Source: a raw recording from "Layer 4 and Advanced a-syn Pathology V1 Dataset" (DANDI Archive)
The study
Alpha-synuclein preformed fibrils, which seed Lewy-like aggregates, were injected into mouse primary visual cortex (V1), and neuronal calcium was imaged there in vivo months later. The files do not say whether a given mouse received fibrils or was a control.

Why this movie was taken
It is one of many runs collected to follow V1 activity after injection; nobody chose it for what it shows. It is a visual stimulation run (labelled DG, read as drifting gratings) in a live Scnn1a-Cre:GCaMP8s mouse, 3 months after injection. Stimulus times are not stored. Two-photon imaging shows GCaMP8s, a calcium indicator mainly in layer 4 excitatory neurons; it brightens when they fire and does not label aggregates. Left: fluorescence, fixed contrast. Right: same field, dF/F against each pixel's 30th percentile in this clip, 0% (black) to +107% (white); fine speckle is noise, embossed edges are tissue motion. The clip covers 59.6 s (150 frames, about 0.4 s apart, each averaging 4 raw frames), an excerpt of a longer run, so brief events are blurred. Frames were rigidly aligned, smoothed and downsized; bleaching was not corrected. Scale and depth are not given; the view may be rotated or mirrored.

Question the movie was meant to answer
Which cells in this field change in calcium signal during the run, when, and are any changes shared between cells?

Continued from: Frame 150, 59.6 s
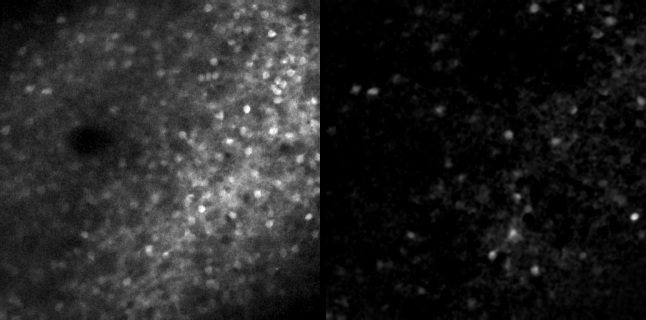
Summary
Layer 4 excitatory neurons in V1 receive visual thalamic input and excite one another. Their spikes admit calcium, which GCaMP8s reports. Throughout this minute the network was sparsely active: small sets of neurons fired while most stayed near baseline, and membership kept changing.

About seven somata were strongly active at the start. After a field-wide dip at 1.2 s and a partly shared rebound, activity passed through staggered sets until 11.2 s. More synchronous recruitment came at 11.6-12.0 s and 15.2-16.0 s. After a deep lull near 20.8 s, a patterned group switched on by 25.2 s, and a compact lower-band group surged at 27.6 s. One of its cells stayed high beyond 36 s, probably through continued firing, tapered by 40.4 s and strengthened again to 44.8 s. Outer-edge, inner-edge and far-upper groups followed at 35.6-40.0 s, then a dispersed group at 44.8-46.0 s. New groups appeared after 49.6 s and at 53.2-53.6 s, and by 59.6 s only a few cells were bright.

Haze between somata fell and returned by up to a fifth with a 4 s rhythm. Quiet somata usually lost less contrast than the haze and stayed equally distinct, so shared dendritic and axonal calcium is a better explanation than focus or brightness alone.

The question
The movie answers this partly. Individual changes are clear: about 145 soma-like sites rose at least 30% above their surroundings at some time, and about 59 did so in more than one episode. Some onsets are shared, most convincingly at 1.6-2.0, 11.6-12.0, 15.2-16.0, 24.4-25.2, 27.6 and 53.2 s, when somata brighten within one or a few intervals while many neighbours do not. Durations usually differ within a group. The haze rhythm is the most widely shared change. The same 4 s period leads in four other grating runs (two from this mouse, two from others) but not in one spontaneous run, so it is probably stimulus-linked. Soma onsets are not clearly locked to it. Without stimulus times, individual visual responses cannot be separated from spontaneous events, and nothing here shows an effect of fibrils.

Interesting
1. Some groups may recur. The far upper end shows bright somata with glowing tissue at both 25.2 and 38.4 s, and a sparse-side pair is weakly raised at 12.4 and 38.4 s and strongly from 53.6 s. One outer-edge cell is active in three long spells (7-13, 28-46 and after 55.6 s). These could be neurons with shared tuning or connections. Confidence is moderate for recurrence and low for cause. Test with whole-run correlations against shuffled data, aligned to grating direction.

2. Shared onset does not set duration. The margin pair rises together at 15.2 s but diverges by 18.4 s, and the 27.6 s cell outlasts its neighbours. Differences in excitability, inhibition or indicator level could explain this. Confidence is high for the divergence, low for mechanism. Test with full-rate spike inference and targeted electrical recording.

3. Haze lows recur about every 4 s (for example 16.8, 20.8, 24.0, 36.4, 40.4, 48.4, 52.4 and 56.8 s), with some shallow and some off-beat, while soma onsets follow the beat only loosely. In layer 2/3 of mouse V1, neuropil responses to gratings are more reliable than those of neighbouring somata (PMC5519560), so haze may track every grating while each cell answers only some. The losses are far smaller in the vessel than in labelled tissue, which argues against evenly added screen light. Confidence is high for the rhythm and moderate for a stimulus cause. Test with stimulus timestamps, a shuttered screen and a calcium-insensitive reference channel.

